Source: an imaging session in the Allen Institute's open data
# Water without control: four motor cortex cells take up the wait for reward while the conditioned neuron stays quiet

One neuron in this mouse's motor cortex was supposed to earn its water. The brighter the cell glowed, the faster a spout slid toward the mouth, and the mouse drank on 110 of 128 trials. Yet the neuron had little to do with it. On 88 of those 110 trials it gave no detectable burst of activity. Its resting glow and the noise of measuring it were enough to bring the spout in.

Activity in the cortex changed all the same. About 13 minutes into the task, four other cells began to fire together as the spout covered its last few millimetres. They fell quiet soon after water came and carried on longer when it did not. Three of them had already been close partners while the mouse rested before the task, and their new activity did not measurably speed the spout. A change that looks like learning thus appeared in cells with no hold on the reward. It came with signs of new body movement, and may instead reflect a change in the mouse's state.

## The circuit and the task

Layer 2/3 of motor cortex is a network of interconnected excitatory neurons. It receives sensory and thalamic input and excites the deeper cells that send commands out of the cortex. A brain–computer interface probes how this network assigns credit: reward is tied to one "conditioned" neuron, and the brain must find out which.

In the published version of this task, mice raise that neuron's activity within minutes, by 2.2-fold at trial 40, while most neighbours change little. Brief bursts then deliver most of the spout's travel in the last second before reward (Daie et al., 2026, bioRxiv preprint).

Here, 29 hand-picked cells were imaged 58 times a second, 150 µm deep in primary motor cortex of a ten-month-old, water-restricted, head-fixed male. The mouse expressed the calcium indicator GCaMP8s in excitatory (Camk2a) neurons, tethered to ribosomes to confine it to cell bodies. Its training history is not recorded. A rest of 104 seconds preceded 27 minutes of task.

After a sound cue, the spout had 10 seconds to travel 7 mm. Its speed followed the amount by which the conditioned neuron's fluorescence exceeded a threshold. Once the spout arrived, a lick released water. The neuron's flicker can be recognised in the signal that drove the spout, which confirms its identity and aligns cells and behaviour to within one frame.

Activity below is given as ΔF/F, the fractional rise over resting fluorescence, after removing a background signal shared across the field. A transient is a brief rise well clear of the noise, probably a burst of spikes. Isolated spikes probably went unseen. Several cells dimmed during the task, some by over 80%, perhaps because a bubble crossed the light path.

## The conditioned neuron had little say

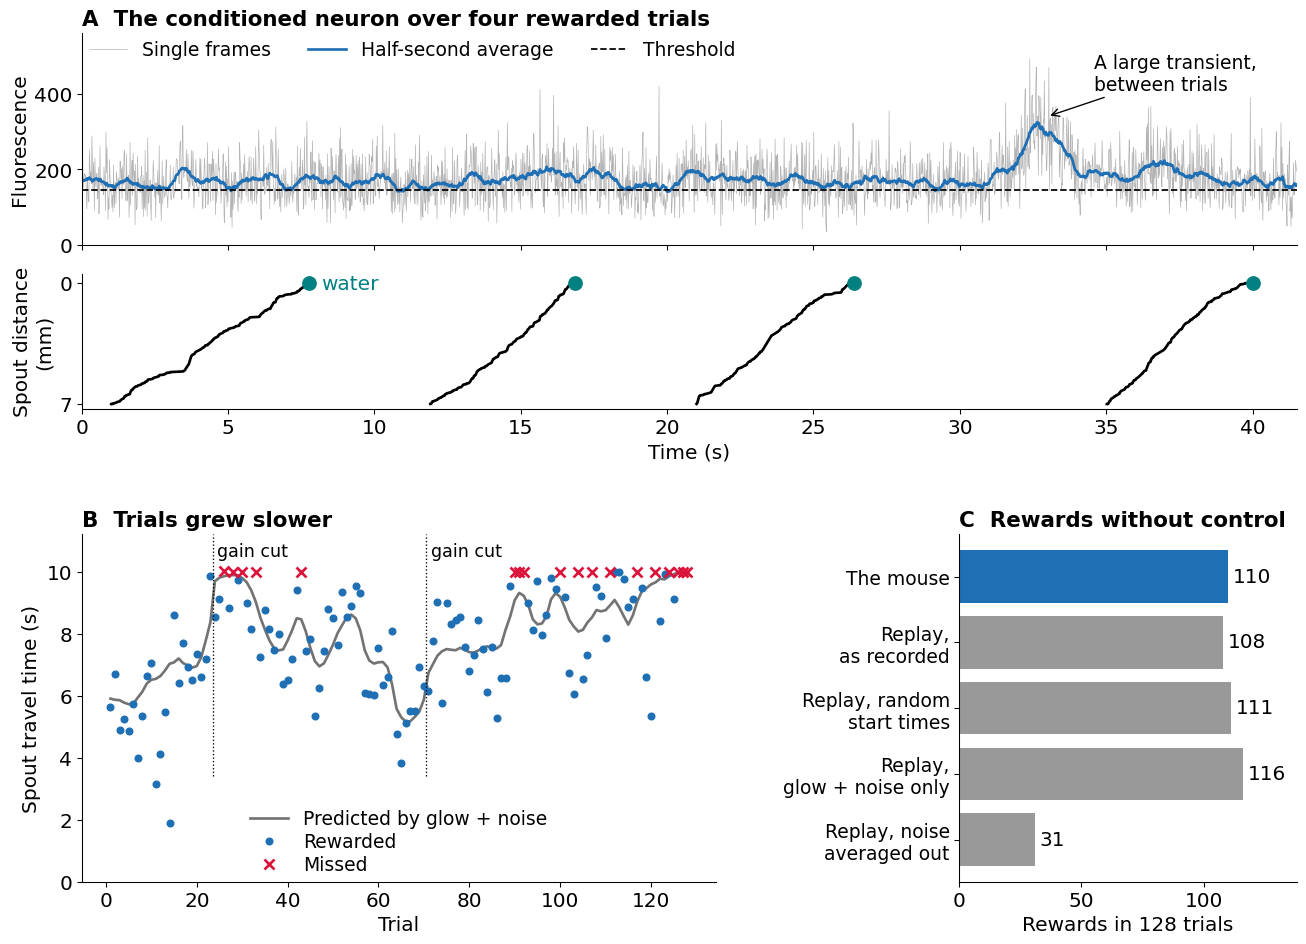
**1. Resting glow and noise moved the spout.** The neuron's resting glow includes light from surrounding tissue and any activity too small to resolve. The threshold lay about 9% below its average, and single frames scattered around that average by 32%. Between transients, 58% of frames therefore crossed the threshold. Each upward flicker pushed the spout forward, and downward flickers could not pull it back. The spout crept in steadily (panel A). The last second of a typical rewarded trial covered only 14% of the distance, and periods with transients supplied about 7% of the total drive.

Replaying the recorded fluorescence through the task's rule gives 108 rewards and closely matches the real travel times (r = 0.95). Starting the trials at random moments gives 111, so the cell's timing relative to the cue was worth nothing. Replacing its signal with only the slowly drifting resting level plus shuffled noise gives 116 (95% range 112–120). Averaging the noise away, while keeping the transients, leaves 31 (panel C).

Performance declined over the session (panel B). The gain, the spout speed per unit of fluorescence, was cut twice, by 16% in all. Across the three settings the mouse succeeded on 23 of 23, 42 of 47 and 45 of 58 trials, and median travel time grew from 6.4 to 7.8 to 9.0 seconds. At the original gain the same signal would have earned 124 rewards. Gain and resting glow together predict most of the slow swings in travel time (r = 0.75).

The noise grew in step with brightness across cells, as photon noise does. Ribosome tethering is known to dim this indicator (Grødem et al., 2023, Nature Communications), which may have contributed. For the mouse, water was close to free.

**2. The conditioned neuron fired sparsely and did not increase its activity.** It produced 40 transients, about 1.5 a minute, with a median height of 0.44 ΔF/F and duration of 1.3 seconds. Such sparseness was ordinary here. Among 21 cells with stable brightness, the median cell gave 1.0 transient a minute (range 0.15–3.8) and spent under 4% of its time in them.

The conditioned neuron gave 22 transients in the first half of the session and 18 in the second. Spout travel took up 60% of the time and contained 55% of their onsets. The cell's activity in the last second before arrival was 0.03 ΔF/F in both halves, and its trend across trials ranked 21st of the 29 cells.

Its bursts did work when they came. The 23 trials containing one took a median of 6.4 seconds, against 8.5 for the rest, and at equal gain the saving averaged 1.4 seconds. The cell was even active on five trials in a row, trials 10 to 14, and finished the last of them in 1.9 seconds. That run did not take hold.

A likely reason is weak contingency. Trials without a transient still paid 84% of the time. A burst between trials could even delay the next cue, which waited for the signal to settle, although only nine such waits contained one. A synaptic rule that strengthens whatever preceded reward would have found this neuron quiet before four rewards in five.

## Four other cells changed

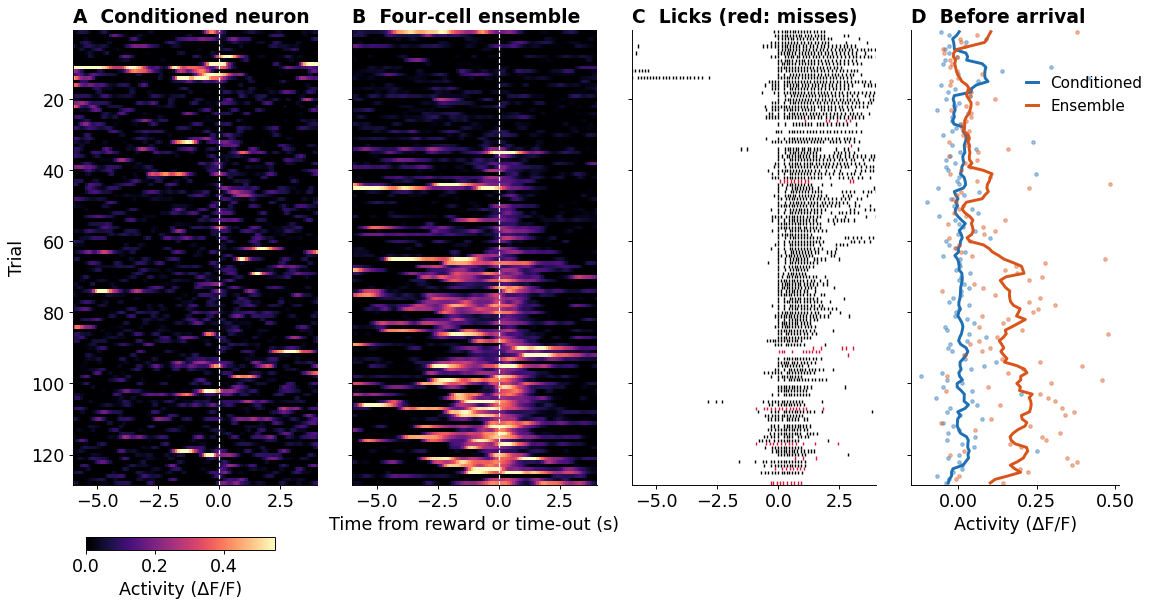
**3. An ensemble became active ahead of reward midway through the session.** Each row of the figure is one trial. The conditioned neuron's events stay scattered (panel A), while four other cells develop a band of activity before reward (panel B).

In the window from 2.5 to 0.5 seconds before the spout arrived or time ran out, these four averaged 0.04 ΔF/F over the first 64 trials and 0.19 over the last 64. They exceeded 0.1 on 7 trials in the first half and 46 in the second. Each gained between 0.11 and 0.24, whereas no other cell gained more than 0.05. The same four led when odd and even trials were considered separately, and none of 1,000 time-shifted versions of their activity matched the late rise. Just after the cue they remained quiet in both halves, at about 0.01.

The change came in two stages. The ensemble first acquired a brief response at the moment of reward, which grew from 0.00 in trials 1–32 to 0.15 in trials 33–64, and later to 0.28. Then, around trial 65, its activity spread back into the approach. This second stage was fairly abrupt (panel D), although a step describes it only somewhat better than a steady climb, explaining 30% of trial-to-trial variance against 23%. It began a few trials before the second gain cut, during a stretch of easy trials. Nor was it simply a product of long waits: first-half trials lasting over 8 seconds reached only 0.02.

The new activity did the mouse no measurable good. Within a trial, the spout's drive was 5% greater when the ensemble was active than when it was quiet, a difference well within chance (52 trials, p = 0.38). Whatever input recruited these cells largely bypassed the conditioned neuron.

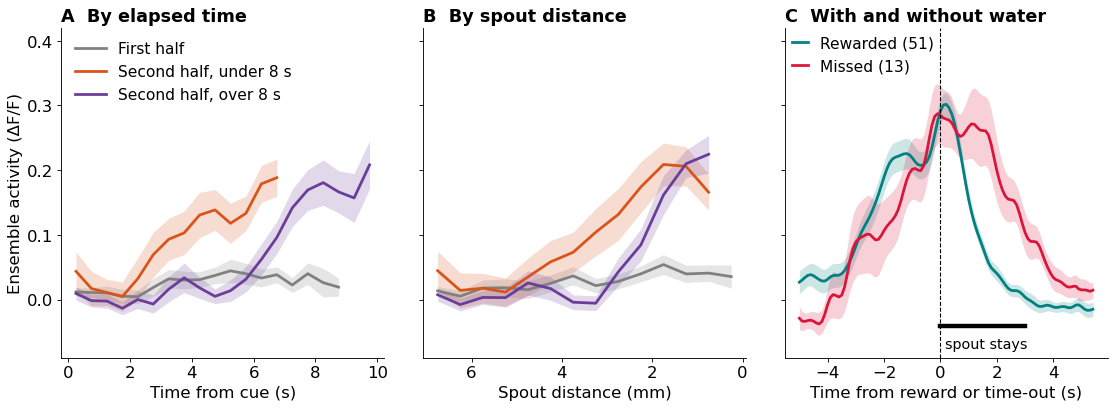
**4. The ensemble followed the spout's approach more closely than the clock.** Because noise set the spout's speed, the session varied distance and elapsed time somewhat independently. On slow trials the cells waited several seconds longer to become active (panel A; shading shows standard errors). Against distance, fast and slow trials come much closer together, both reaching about 0.2 ΔF/F with 1–2 mm to go (panel B).

Six seconds after the cue, the ensemble stood at 0.16 if the spout was within 2.5 mm and at 0.02 if it was farther away. On held-out trials, distance predicted 20% of the ensemble's moment-to-moment variance and elapsed time predicted 11%. Distance did better on 47 of 64 trials, and adding elapsed time to it gave no improvement. Time left until the outcome did as well as distance, so the cells could be following either the spout or the nearness of reward.

They were not a precise ruler. They started farther out on fast trials, and most of their variance remains unexplained. Their smooth average ramp is built from separate bursts, 40 of 65 of which began during the spout's last 3 mm of travel, a period that filled a quarter of the time.

The four rose together, reaching half height about 2 seconds before reward, and their average peaked within 0.3 seconds after it. The wider population was also organised around reward, with about a dozen of the 29 cells locked to it in the second half, most of them weakly. One cell outside the ensemble ramped up before arrival in both halves of the session. Another peaked about 1.2 seconds after the water in both. Finer ordering was unreliable in the second half, and no cell brightened detectably at the cue.

The mouse probably sensed the spout coming. In the published apparatus a pole on the spout touches the whiskers (Daie et al., 2026), and touch is a plausible route here too. But the spout made the same journey in the first half and drew little response, so something changed in how the mouse sensed it or reacted to it.

**5. The activity faded after water and lingered after a miss.** The spout stayed in place for at least 3 seconds after every trial. On the 51 rewarded trials of the second half, the ensemble fell to half its peak 1.0 second after the water, with the spout still at the mouth. On the 13 misses, when the spout stopped less than 2 mm short, it rose equally high but took 2 to 3 seconds to fall by half (panel C). Between 1.5 and 3 seconds after the outcome it averaged 0.03 after water and 0.18 after a miss (p < 0.001). Three misses raise that average, but the median miss still stood at 0.11.

A nearby spout is therefore not enough to keep these cells active, and water is not needed to start them. Licking alone does not drive them either. In the first 32 trials they sat at 0.00 while the mouse lapped seven times a second, although later their peak coincided with the first licks. In the second half, the tongue first touched the spout about 2 seconds after it passed the 2 mm mark, by which point the cells were already active.

The cells behave as though they belong to an effort to get the water, which stops when it succeeds. That effort could well be physical. The brain itself stayed displaced after a miss, about 1.3 µm farther than after water, although this accounts for only part of the lingering activity. The lingering did not grow with the number of tongue contacts, but licks into empty air would have gone unrecorded.

## Where the ensemble came from

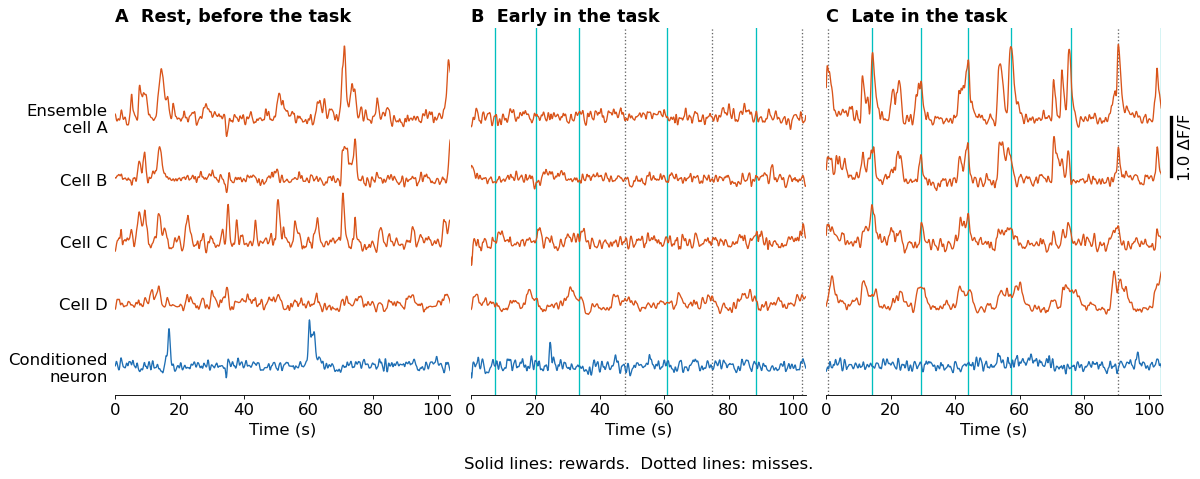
**6. The core of the ensemble was coupled before the task began.** At rest, with no trials running, cells A, B and C already burst together (panel A), with correlations of 0.45 to 0.68. Cell D was a loose member, correlated with C (0.44) but not with A (−0.03). The mean over the four was 0.40, against about zero for other pairs once the shared background was removed. Of the 12,650 groups of four that can be drawn from 25 usable cells, only four were more tightly coupled. This is an independent test, because the ensemble was identified from the task alone.

The group had no sharp edge. At rest it extended to other cells that gained little in the task. Late in the task a fifth, heavily dimmed cell followed its core as closely as cell D did.

Early in the task the ensemble was nearly silent (panel B). Joint bursts fell from 3.4 a minute at rest, an estimate based on six events, to 0.6 a minute in the first half. They returned at 4.6 a minute in the second half (panel C). Their median height was 0.44 ΔF/F both at rest and late in the task. The cells' correlation was 0.35 in the first half and 0.56 in the second.

What changed, then, was mainly how often and when an existing group fired. Mutual excitation could bind such a group, and so could shared input tied to a movement: even at rest, the cells tended to be more active when the brain jolted (0.13 against 0.05, from eight jolts). The task need only have supplied a new trigger. The conditioned neuron stood outside the group throughout, with correlations of −0.09 at rest and 0.06 late in the task. Recruiting the ensemble was unlikely to bring that neuron along.

**7. The ensemble's return came with a change in the animal.** The bout of licking after each reward shrank from 3.3 seconds in the first quarter of the session to 1.2 seconds in the last, which suggests fading thirst. The brain also began to move in time with the trials. In the second half it shifted sideways by about 1.4 µm on average as the spout neared, a shift absent in the first half. Ensemble activity correlated with this displacement (r = 0.44). The mouse may have begun to brace, reach or work its jaw while it waited.

Tissue movement can also fake activity, but it is unlikely to explain the whole signal. At moments with no measurable sideways shift, the ensemble still stood at 0.12 with the spout near and −0.02 with it far, and all four cells showed the difference. The strongest cell had the fast rise and slow decay of calcium transients. The shared background gained only 0.01 before arrival, and occasional large bursts early in the task show that the cells were visible then. Cell A's resting glow was 28% brighter in the second half, but cell B gained its response with no such change.

Two doubts remain. Movement was tracked only once a second, in 2 µm steps, and not reliably in depth; the slow, smooth signal of cell D is the most open to that explanation. Cells A and B were also alike enough (r = 0.7) that they could be parts of one neuron, although their measurement noise was independent and each had some events without the other.

## What it adds up to

This one session shows that a high success rate can coexist with almost no neural control. It also shows that a small, largely pre-existing group of layer 2/3 cells can become tied to approaching reward within minutes without measurably helping to obtain it. With 29 selected cells, it cannot say how common such groups are.

Other work shows that movement-related activity is widespread in the mouse brain, and includes movements the task never asked for (Wang et al., 2025, Nature Neuroscience). Mice also pass between performance states lasting minutes, which track arousal and such movements (Hulsey et al., 2024, Cell Reports).

My guess is that the ensemble belongs to a movement the mouse made now and then at rest, withheld while it was thirsty and still, and later made whenever the spout drew near. Water nearly always followed, so the movement may have been reinforced by coincidence, like a superstition. A simpler possibility is that a less thirsty mouse grew restless, and no synapse changed at all. The session's face video, not examined here, might show whether there was such a movement. Starting a session with a partly sated mouse would help separate state from learning: a change of state should bring the ensemble in from the first trials, while a learned habit should again need dozens of rewards.

